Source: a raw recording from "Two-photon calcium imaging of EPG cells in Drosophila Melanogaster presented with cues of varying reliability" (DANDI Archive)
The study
The authors image EPG neurons, the head-direction (compass) cells of the Drosophila central complex, in head-fixed flies walking on an air-supported ball, with a visual stripe and/or wind as direction cues. It asks how cue reliability shapes the head-direction signal, and how cues are combined and learned.

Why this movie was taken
It is one of many recordings, not chosen for its content. Adult female, fly 65, 60D05/GCaMP7f (brighter when calcium rises). A bright stripe rotates in open loop, independent of the fly's turns; its speed, direction and position are not given. Two-photon imaging of the protocerebral bridge, which runs across the frame; each half maps the full circle of directions. Top: fluorescence, mean of 12 planes. Bottom: rise above each pixel's 20th percentile in the clip; leftover brain movement also shows there. 138 frames, 0 to 29.88 s, about 0.22 s apart, each averaging 2 volumes. Rigid in-plane motion correction (up to 4.7 raw px), smoothed, fixed contrast; depth is lost; bleaching uncorrected; rotated 90 degrees, possibly mirrored; scale not recorded. Cumulative heading: between about 4 and -73 degrees until 13 s, then mostly rising to 133 at 24 s, then 122 to 124 until 27 s.

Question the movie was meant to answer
Does activity across the bridge change over time while the stripe rotates, where, and does any change relate to the fly's own turning?

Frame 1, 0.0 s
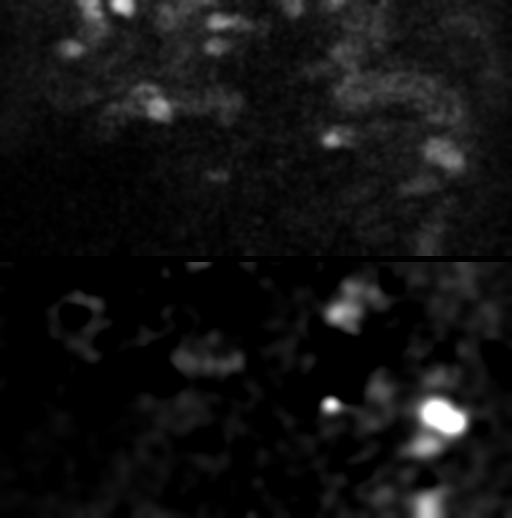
The system is the fly's compass. Each EPG neuron has its dendrites in one wedge of the ring-shaped ellipsoid body and sends an axon to a glomerulus of the protocerebral bridge, so each bridge half carries a copy of the full circle of directions (PMC9477501). In other work, mutual excitation and broad inhibition confine activity to one bump. PEN neurons push it around as the fly turns (PMC5440168), while visual ring neurons, which inhibit EPGs through plastic synapses (PMC12724720), anchor it to cues. Here the stripe rotates regardless of the fly's turns, so vision and self-motion can disagree, and the movie tests which one activity follows.

At the start, the brightest signals are probably not compass activity. The focus beside the lateral end of one half, the smaller spot closer to the midline and the patch above it appear in the same places in the first frame of another recording from this fly, so they most likely reflect a brief difference in imaging depth as scanning begins. The opposite half shows only a weak rise, toward its medial part. Because the two copies repeat about eight glomeruli apart, that rise should pair with lateral activity in the first half, where the bright focus would hide it. The bump's position therefore cannot be judged yet. Some compact spots, especially those bright near the upper edge, may be EPG cell bodies.

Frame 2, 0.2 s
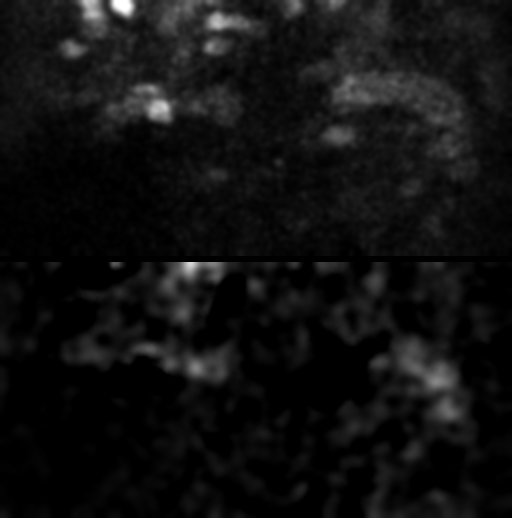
The compass signal begins to emerge as the bright lateral focus disappears. That focus drops from saturation to a faint rise within one 0.22 s frame, while the smaller focus nearer the midline fades and shifts slightly. GCaMP7f needs about 0.28 s to lose even half its signal in vivo (PMC10060165), so falling calcium cannot explain the loss. The imaged planes more likely settled from a slightly different depth that had shown another bright structure, perhaps a cell body or neurite.

With that gone, the curved band of EPG axon terminals in this half of the bridge stands out more clearly. A weaker rise remains along its lateral bend, and the opposite half shows one toward its medial part. That pairing fits one direction represented twice, but both rises are close to frame-to-frame flicker. Whether activity has moved, or follows the stripe or the fly's turning, cannot be judged from this interval.

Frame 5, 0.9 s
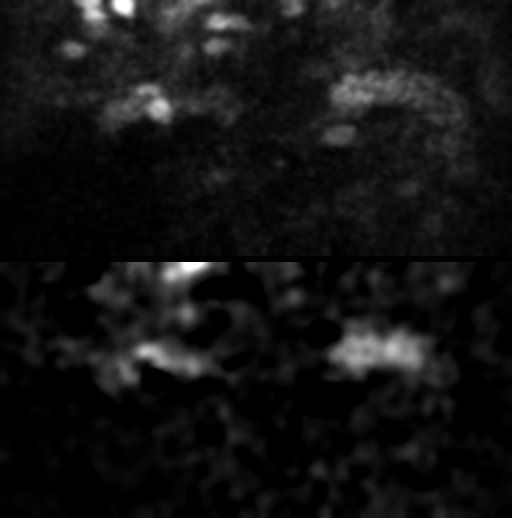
The compass bump is now moving along the bridge. In the half with the clear curved band, raised calcium shifts from the lateral bend to the medial part in steps over about 0.7 s, and brightens as it arrives. In the other half, a weaker rise moves from the medial part laterally. Both copies therefore travel the same way across the bridge, as expected when one bump rotates around the ellipsoid body. The compact bright spots beside both halves barely move, so in-plane brain movement is an unlikely cause. The faint paired rises at 0.2 s, which I called close to flicker, were probably this bump.

As one set of EPG neurons falls quiet, its neighbours take over, probably pushed by PEN input or pulled by the rotating stripe. The shift covers very roughly a third of a bridge half, perhaps 100 degrees. Heading differs by only about 4 degrees between 0 and 1 s, so net turning can hardly explain it; the stripe is a likelier driver, unless the fly made brief turns that cancelled.

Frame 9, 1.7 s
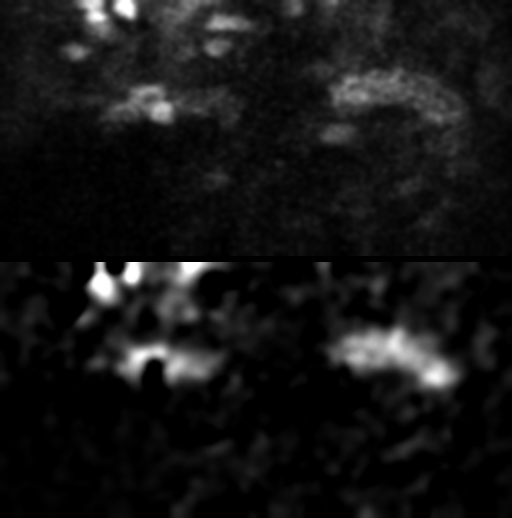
The compass bump has stopped moving and is now spreading back the way it came. Where the EPG band is clear, activity stays strongest in the medial part until about 1.3 s. It then extends outward, and by 1.7 s the terminals at the lateral bend are among the brightest. In the other half, the medial terminals gain calcium over the last 0.4 s. Both copies thus extend in the same direction across the bridge, as expected if a single bump is reversing.

The earlier terminals stay bright, so the bump broadens more than it jumps. Slow GCaMP7f decay could explain part of this. So could competition between two inputs, for example the stripe's position and a PEN self-motion signal, but that is a guess.

The reversal falls within a strong turn: heading drops by 72 degrees between the 1 and 2 s readings, the largest one-second change on record. A PEN signal from that turn is therefore a likely push. Probable cell bodies near the upper edge also brighten, but the compact spots shift slightly, so brain movement may contribute there and beside the dark notch. The lateral-bend rise is harder to explain that way.

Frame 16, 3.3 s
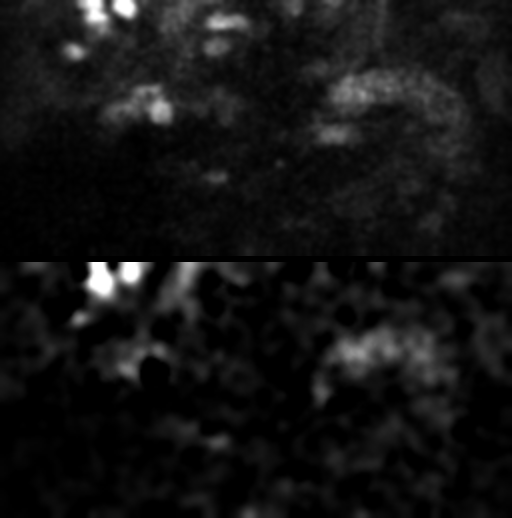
The compass bump reverses a second time, then weakens. By 2.0 s it is strongest from the arch to the lateral bend of the clear EPG band, which supports the reversal suggested at 1.7 s. Activity then retreats: the arch leads at 2.2 s and the medial terminals at 2.8 s, as the lateral ones quieten. In the other half, the most medial terminals lose calcium, leaving a faint rise more laterally. That fits one direction shifting in both copies, though the fading makes the second copy weak evidence.

By 3.3 s only a low, broad rise remains in the clear band. EPG drive has probably fallen: in other work, bump strength grows with turning speed (PMC5440168), and turning is slowing here. The bright probable cell bodies persist, so general dimming is unlikely, but small changes in nearby spots leave some depth movement possible.

This back-and-forth would not fit simple tracking of a stripe turning steadily one way. It does fit the fly's turning: the bump is farthest out when heading is lowest, at 2 s, and moves back inward as heading recovers by about 40 degrees by 3 s. PEN input could carry that signal, although two turns sampled once a second are limited evidence.

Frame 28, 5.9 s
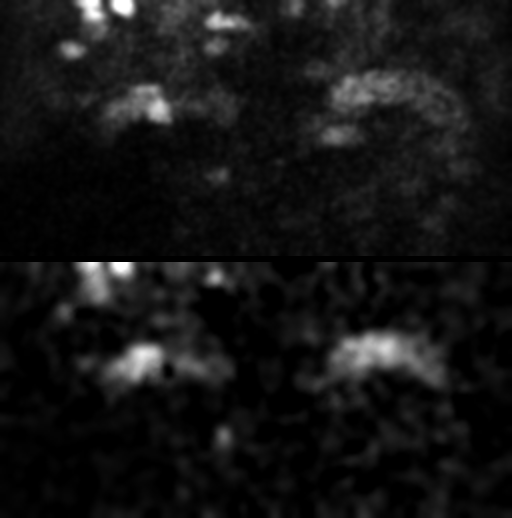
The compass bump reverses a third time, then strengthens in both bridge halves. The broad, weak rise at 3.3 s now looks like a brief transition rather than a lasting loss of EPG drive, because by 3.7 s calcium is concentrated in a compact focus at the medial end of the clear band. It includes the patch just below, probably the most medial terminals. From 4.6 s, activity moves outward along the arch, brightening and reaching toward the lateral bend by 5.9 s as the medial patch quietens. In the other half, a rise appears laterally around 5.0 s, then grows and extends medially.

These shifts run the same way across the bridge, so one bump drifting around the ring explains them better than two independent changes. The second copy overlaps the dark notch, where brain movement may contribute.

The bump waits at the medial end while heading is nearly steady, between -17 and -14 degrees from 4 to 5 s, and completes its outward drift as heading falls by 59 degrees between 5 and 6 s. That repeats the pairing of falling heading with outward movement seen near 2 s, so self-motion input through PEN neurons is a likely contributor. It would also fit the brightening, because EPG bumps grow with turning speed in other work (PMC5440168). The first step outward, near 4.6 s, comes before the recorded drop, so the stripe or internal drift may add to it.

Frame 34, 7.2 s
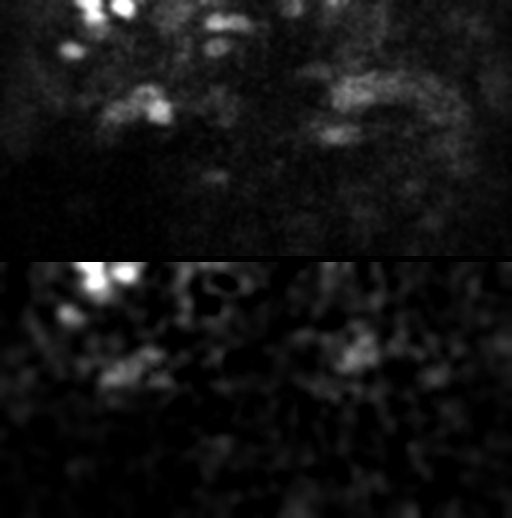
The compass bump narrows and then weakens, with at most a small drift back. In the clear EPG band, the lateral bend quietens from 5.9 to 6.8 s while the arch stays active. In the other half, the faint medial arm is lost by about 6.3 s, and the remaining activity extends slightly laterally. Both copies thus lose activity on the same side across the bridge, as expected if one bump is trimmed on one flank. Its peak in the clear band hardly moves, so this is weaker evidence for a reversal than the earlier shifts. The narrowing probably reflects inhibition silencing that flank while recurrent excitation sustains the rest.

Both copies fade together between 7.0 and 7.2 s, suggesting a shared loss of EPG drive. That fall is fast for GCaMP7f, and nearby spots change slightly, so depth movement may contribute. The renewed strengthening at 5.9 s was therefore brief. Heading recovers by 24 degrees between 6 and 7 s, so the slight inward shift again goes the way the earlier turns would predict, though it is too small to separate turning from the stripe.

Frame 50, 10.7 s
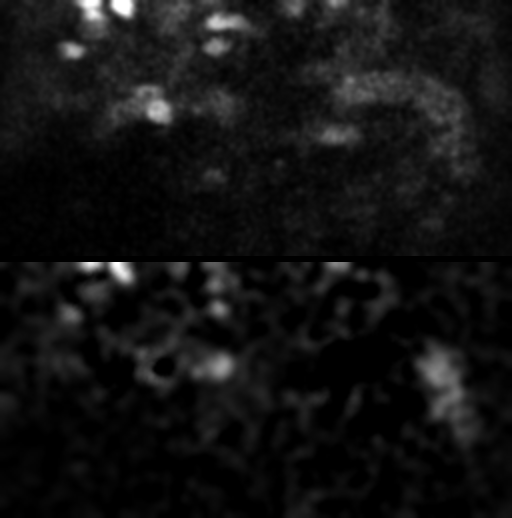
The compass bump continues inward to the medial end of the clear EPG band, then swings back across most of its range. By 7.9 s calcium is concentrated in the most medial terminals, while the other half is nearly silent, probably because its copy lies too far lateral to be seen. After 8.3 s the bump moves outward and brightens in both halves, then weakens with a slight retreat at 9.6 s. The last step is abrupt: at 10.3 s the clear band is almost silent, and by 10.5 to 10.7 s the lateral bend is active, with the other half's medial arm. The dimming at 7.2 s was therefore probably a transition, not a sustained loss of drive.

Both copies again shift in the same direction across the bridge. Movement near the dark notch distorts the second copy, but hardly explains the lateral-bend rise. The outward move into the arch comes as heading falls by 21 degrees between 8 and 9 s, reaching a low point at 9 s when the bump is brightest there, as it did near 2 and 6 s. Turning may again contribute. The final step to the bend does not fit, because heading stays within about a degree between 10 and 11 s. The whole swing, roughly 200 degrees, is also far larger than the turn, so stripe input or internal drift probably takes over.

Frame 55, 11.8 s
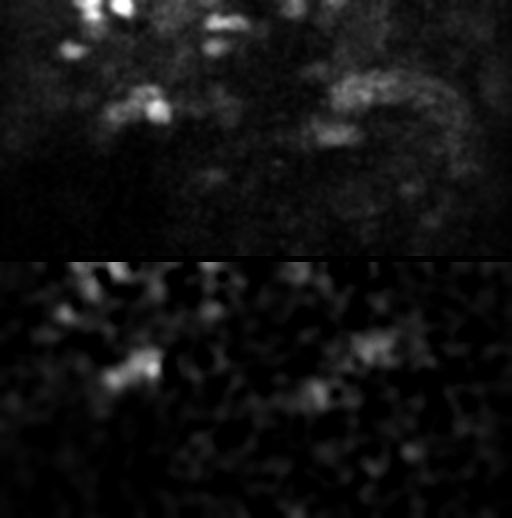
The compass bump leaves the lateral bend and re-forms near the medial end of the clear EPG band, more like a jump than the smooth drifts before it. Both copies are strong at 10.9 s. By 11.1 s the bend's outer tail has quietened, while weakening activity in the other half spreads laterally, hinting at a retreat. At 11.3 s both copies have almost gone and the probable most medial terminals light up, with no clear activity crossing the arch between. By 11.8 s the medial arch joins them, and the other half regains calcium in its lateral terminals, again pairing the two copies.

Probably EPGs at the old direction were inhibited as new input recruited another set; in other work, strong visual input can make the bump jump. A fast, dim sweep, or passage around the ring's other side, remains possible, since the band's two ends code neighbouring directions. Movement near the bright lateral spot may exaggerate its rise. Heading rises by about 35 degrees between 11 and 12 s. If the bump crossed the arch it moved well over 100 degrees, more than normal-gain turning would give; if it slipped over the boundary, the step could be shorter.

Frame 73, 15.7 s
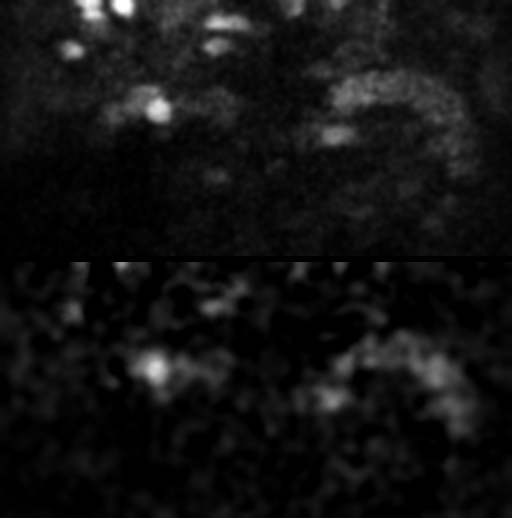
The compass bump stays fairly weak but keeps travelling, and later in this interval it probably rotates one way. In the clear EPG band, activity reaches the lateral bend by 12.6 s as the other half's medial arm joins it. It is back in the most medial terminals by 13.5 s, and the bend is active again at 14.0 s. From there it works inward through the arch, is strongest in the medial arch at 15.0 s and in the medial patch at 15.3 s. At 15.5 s the outer arch and bend rise while the medial arch has quietened, and the other half regains its medial arm.

Because each half maps a full circle, its two ends code neighbouring directions, so the step from patch to bend looks like the bump crossing that boundary. The displacement over 100 degrees I inferred at 11.8 s could also have been a short wrap-around step.

From 14.0 to 15.7 s this makes roughly one full lap, while heading rises by only 14 degrees between 14 and 16 s, so turning cannot be the main cause. The stripe is the likeliest driver: in another fly of this dataset, whose heading stayed within a degree for 11 s, the bump circled one way about every 1.9 s. The patch stays partly active throughout, so two competing inputs remain possible.

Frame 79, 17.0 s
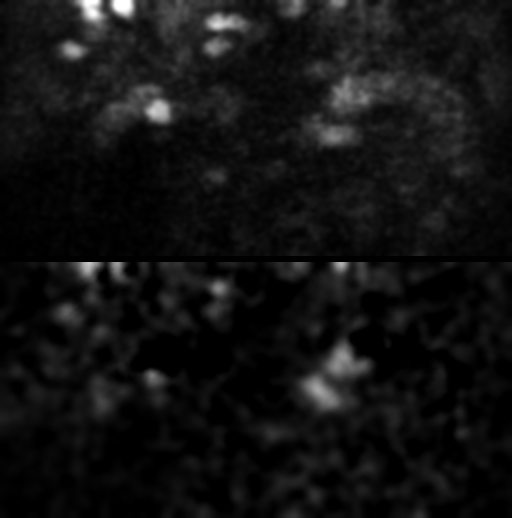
The compass bump keeps travelling inward along the bridge, ending compact at the medial end of the clear EPG band. The lower lateral bend quietens first, by 16.4 s, activity centres on the outer arch at 16.6 s, and by 17.0 s only the medial arch and the patch below it stay raised. In the other half, the medial arm fades as activity strengthens laterally, then leaves a faint lateral rise. Both copies again shift the same way.

This repeats the bend-to-arch-to-patch order seen from 14.0 to 15.3 s and follows the boundary crossing suggested near 15.5 s. It is therefore better read as a second inward sweep of a one-way rotation than as a reversal. The final step is less smooth: at 16.8 s a faint outer-arch rise coexists with the medial focus, so inhibition may be silencing the old direction as new input wins.

Heading rises by about 21 degrees between 16 and 17 s, far less than the roughly 200 degrees the bump covers. Turning alone therefore poorly explains the sweep, and the rotating stripe is a likelier driver, although brief fast turns cannot be excluded.

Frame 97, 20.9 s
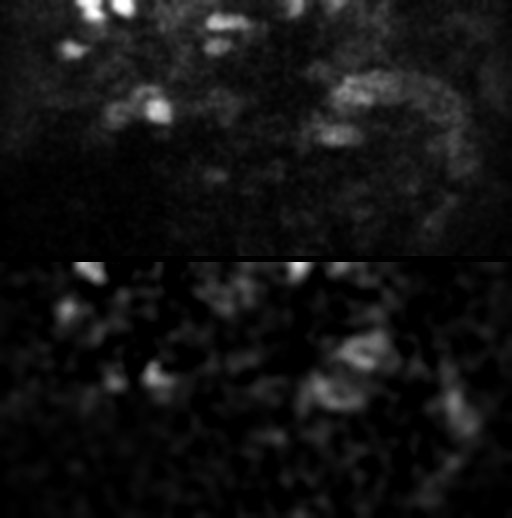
The compass bump parks at one direction, swings out briefly, then broadens across the end of its range. From 17.4 to 19.2 s, calcium stays in the most medial terminals of the clear EPG band while the arch sits near its floor. The other half is nearly silent, its copy again probably too far lateral to see. Recurrent excitation and broad inhibition probably hold this compact state. Heading rises by 24 degrees between 17 and 18 s but by only 1 degree between 18 and 19 s, so for much of the pause the fly was making no net turn. If the stripe kept rotating, the bump stopped following it here.

By 19.6 s the bump has moved into the arch, and the other half's lateral terminals brighten with it; heading slips back by 9 degrees between 19 and 20 s, the direction that accompanied outward moves early on, but too little to be decisive. By 20.3 s the medial terminals are active again. At 20.9 s they and the arch weaken as the lateral bend lights up. Activity at both ends supports the boundary crossing proposed at 15.7 s, because the ends code neighbouring directions. The persisting arch activity instead leaves two competing inputs possible, and depth movement could add to the weak lateral rise.

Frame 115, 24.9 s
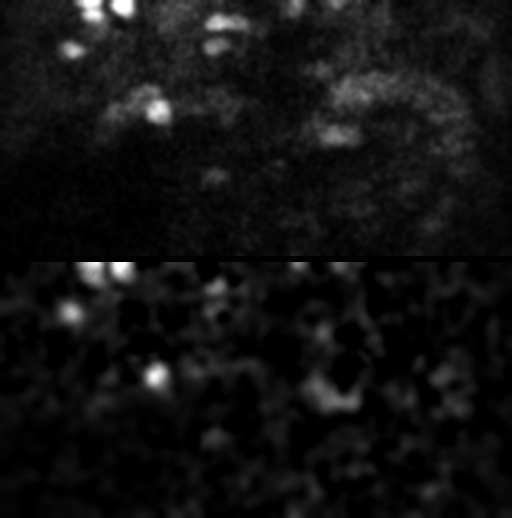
The compass bump appears to cross the circle's boundary, then travel inward along the bridge. By 21.6 s the arch of the clear EPG band is quiet while the lateral bend and, weakly, the medial terminals stay active. This favours the crossing proposed at 20.9 s over competition with the arch. Activity fills the arch at 22.2 s and reaches the medial end by 22.9 s, as the other half's activity shifts laterally.

From 20.9 s this is nearly a full one-way rotation, while heading rises by only 24 degrees between 20 and 23 s. Turning therefore cannot be the main cause, and stripe input is the likeliest one.

By 23.6 s both copies have activity toward the bend and medial arm, and by 24.2 s it has returned inward. A reversal is possible, but the medial patch peaks at 21.2 and 23.1 s and leads again at 24.9 s, close to the 1.9 s lap seen in another fly of this dataset, so another fast lap is more likely. At 24.9 s only weak activity remains at both ends of the clear band, suggesting low drive near the boundary. The spot beside the notch stays bright as the neighbouring terminals fade, so it is a poor bump marker.

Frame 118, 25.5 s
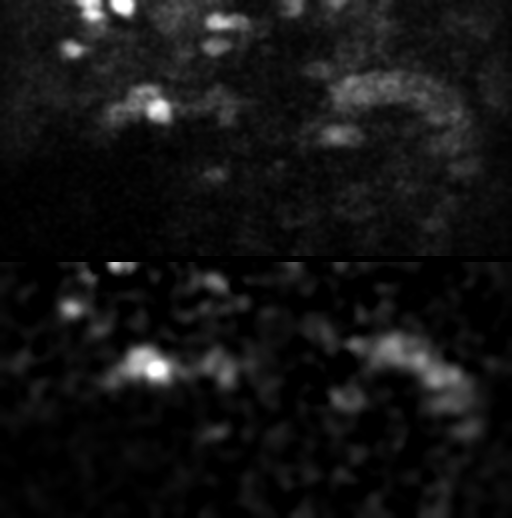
The compass bump crosses the circle's boundary again and continues inward, regaining strength. In the clear EPG band, the medial patch fades from 25.1 s as the lateral bend brightens, while the arch between them stays near its floor. By 25.5 s activity runs from the bend well into the arch. The other half follows in the same direction: a faint medial arm appears first, then terminals around the steady spot beside the notch brighten, which makes movement of that spot alone an unlikely cause.

This repeats the order seen from 20.9 to 22.2 s, so the weak state at 24.9 s was probably the handover between the two ends, and one-way rotation gains further support.

Heading stays near 122 to 124 degrees here, so net turning can hardly explain the shift. The rotating stripe, acting through ring neurons, is a likelier driver; internal drift or brief, cancelling turns remain possible.

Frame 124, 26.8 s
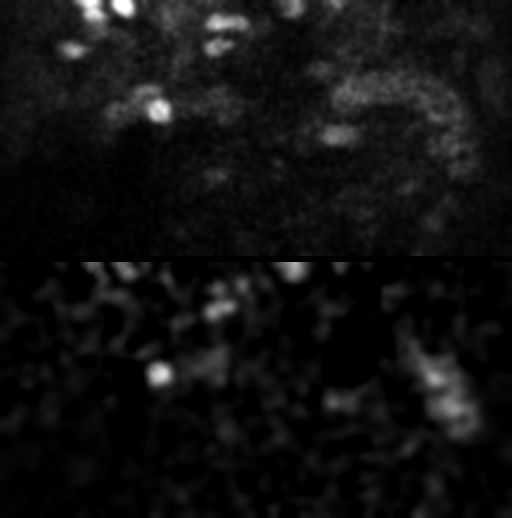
The compass bump stops its inward travel and reverses, retreating to the lateral bend of the clear EPG band. At 25.7 s activity still spans the arch and bend; by 26.0 s the bend dominates, and between 26.4 and 26.6 s the arch drops out, leaving a compact stretch along the bend. In the other half, terminals lateral to the steady spot quieten from 26.2 s as the medial arm brightens, so both copies shift the same way. That arm then fades to a faint rise, perhaps because this copy is weaker or partly out of the imaged planes.

The medial patch stays weak, so the bump backs up rather than completing a lap. This undercuts the one-way rotation I favoured at 25.5 s.

Heading still averages 122 to 124 degrees, so net turning poorly explains the retreat. Steady stripe tracking does not fit either, unless the stripe reversed; internal drift or competition between visual and self-motion inputs is possible.

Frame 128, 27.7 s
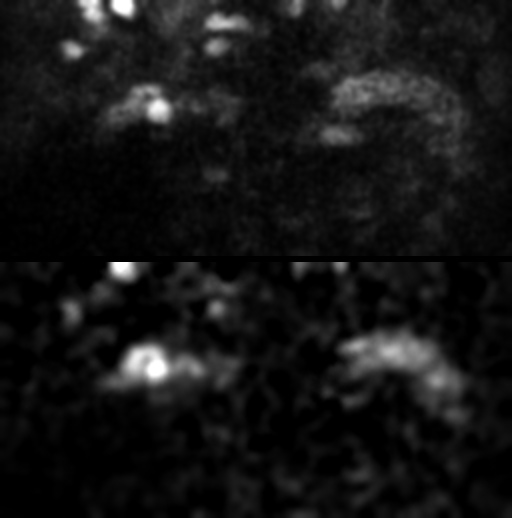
The compass bump holds briefly at the lateral bend, then resumes its inward travel and strengthens. Until 27.3 s, calcium in the clear EPG band stays along the bend, while the other half's medial arm recovers from 27.0 s, so its fading at 26.8 s was only brief. At 27.5 s activity spreads into the outer arch, and by 27.7 s the arch leads as the lower bend quietens. In the other half, terminals around and lateral to the steady spot brighten strongly while the medial arm persists more weakly. Both copies again shift the same way across the bridge, which brain movement would hardly produce.

The retreat I described at 26.8 s now looks like a short back-step and pause within an overall inward movement. EPGs along the leading flank are probably being recruited as inhibition silences the trailing one, and the brightening suggests stronger drive. The main shift comes after 27 s, where no heading is given, so a turn, the stripe or internal drift could each have caused it.

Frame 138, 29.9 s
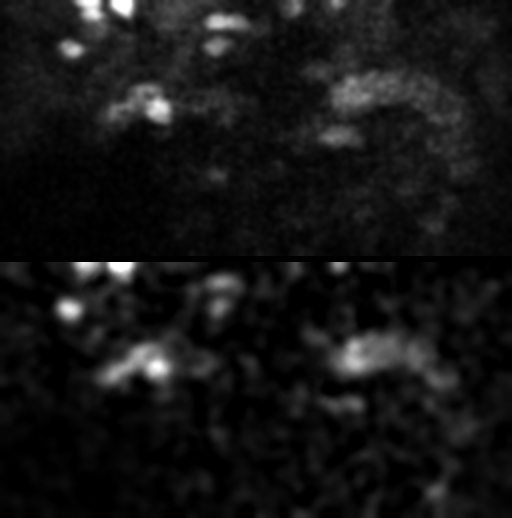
The compass bump continues inward, then slows and settles at the medial arch of the clear EPG band. The lateral bend quietens by 28.1 to 28.4 s as calcium concentrates in the arch. In the other half, the medial arm fades by 28.8 s while activity persists lateral to the steady spot, so both copies shift the same way. This supports the inward travel described at 27.7 s. The medial patch lights up briefly at 28.8 to 29.0 s while the arch stays active, then fades, so the bump touches its end of the range without completing a lap.

Both copies weaken at 28.8 s and only partly recover, remaining near the same direction. EPG drive probably dips while recurrent excitation preserves the position, though slight depth movement could contribute.

Over the whole movie, the bump first swings outward as the fly's heading falls, near 2, 6 and 9 s, and later runs mostly inward, with a period near 1.9 s that net turning cannot produce. Self-motion therefore probably contributes early and the stripe later, but without the stripe's position or finer heading this stays an inference, and pauses such as that before 19 s fit neither driver simply.

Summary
EPG neurons carry a head-direction bump from the ellipsoid body to both halves of the bridge, so one direction appears twice (PMC9477501). In other work, recurrent excitation and broad inhibition hold the bump, PEN neurons shift it with turning (PMC5440168), and ring neurons tie it to visual cues (PMC12724720).

The bright focus at 0 s was probably a brief depth difference as scanning began; the same fly's other recording starts with the same focus. From 0.2 to 0.9 s the bump moved medially in the clear band, then swung outward by 2.0, 5.9 and 8.9 s and returned each time, weakening near 3.3 and 7.2 s. It stepped abruptly to the lateral bend by 10.7 s and re-formed medially by 11.8 s. After an outward visit to the bend at 12.6 s it ran mostly inward, from bend to arch to medial patch, probably crossing the circle's boundary near 15.5, 21 and 25 s. It parked at the medial end from 17.4 to 19.2 s, stepped back at 26.8 s, then moved inward to settle in the medial arch. Where both copies were visible, they usually shifted the same way across the bridge.

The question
Activity clearly changes over time, along the arch, bend and medial end of the clear band, with paired but weaker shifts in the other half (0.2 to 0.9, 8.3 to 10.7, 15.0 to 17.0 and 27.3 to 28.4 s). Its link to turning seems to change. Until about 9 s the bump's three outward peaks (2.0, 5.9, 8.9 s) coincide with the three low points of heading (2, 6, 9 s), and the same fly's other recording shows the same relation, so turning probably contributes. It is not the whole cause: the bump moved about 100 degrees in the first second while heading changed by 4. From about 10 s, both halves carry a rhythm of about 1.9 s running inward, while heading rises far too slowly to produce it (24 degrees from 20 to 23 s), and the bump also moves while heading holds at 122 to 124 degrees (25.1 to 26.8 s). A 1.9 s rhythm appears in open-loop recordings from two other flies, one of which was barely turning, but not in a closed-loop one. The stripe is therefore the likely driver, although its position and speed are not given. Brief turns and internal drift remain possible.

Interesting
1. The bump appears to follow turning first and a 1.9 s rhythm later. Visual input may have gained weight over self-motion as ring-neuron synapses adjusted, or the fly's turns simply became slower. Confidence is moderate for the change, low for the cause. Test: regress bump velocity on stripe position and finely sampled heading in successive windows.

2. Activity sometimes vanishes at one end of the clear band and appears at the other while the arch between stays quiet (11.1 to 11.8, 24.9 to 25.5 s). This could be a short step across the circle's boundary or a true jump. Confidence is moderate for a crossing at 25 s, low at 11 s. Test: image the ellipsoid body ring faster.

3. The bump stays compact from 17.4 to 19.2 s, and heading changes by only 1 degree between 18 and 19 s. Recurrent circuitry may hold it at the fly's own heading against visual input, if the stripe was still rotating. Confidence is low. Test: align to stripe and ball traces, and silence ring neurons.

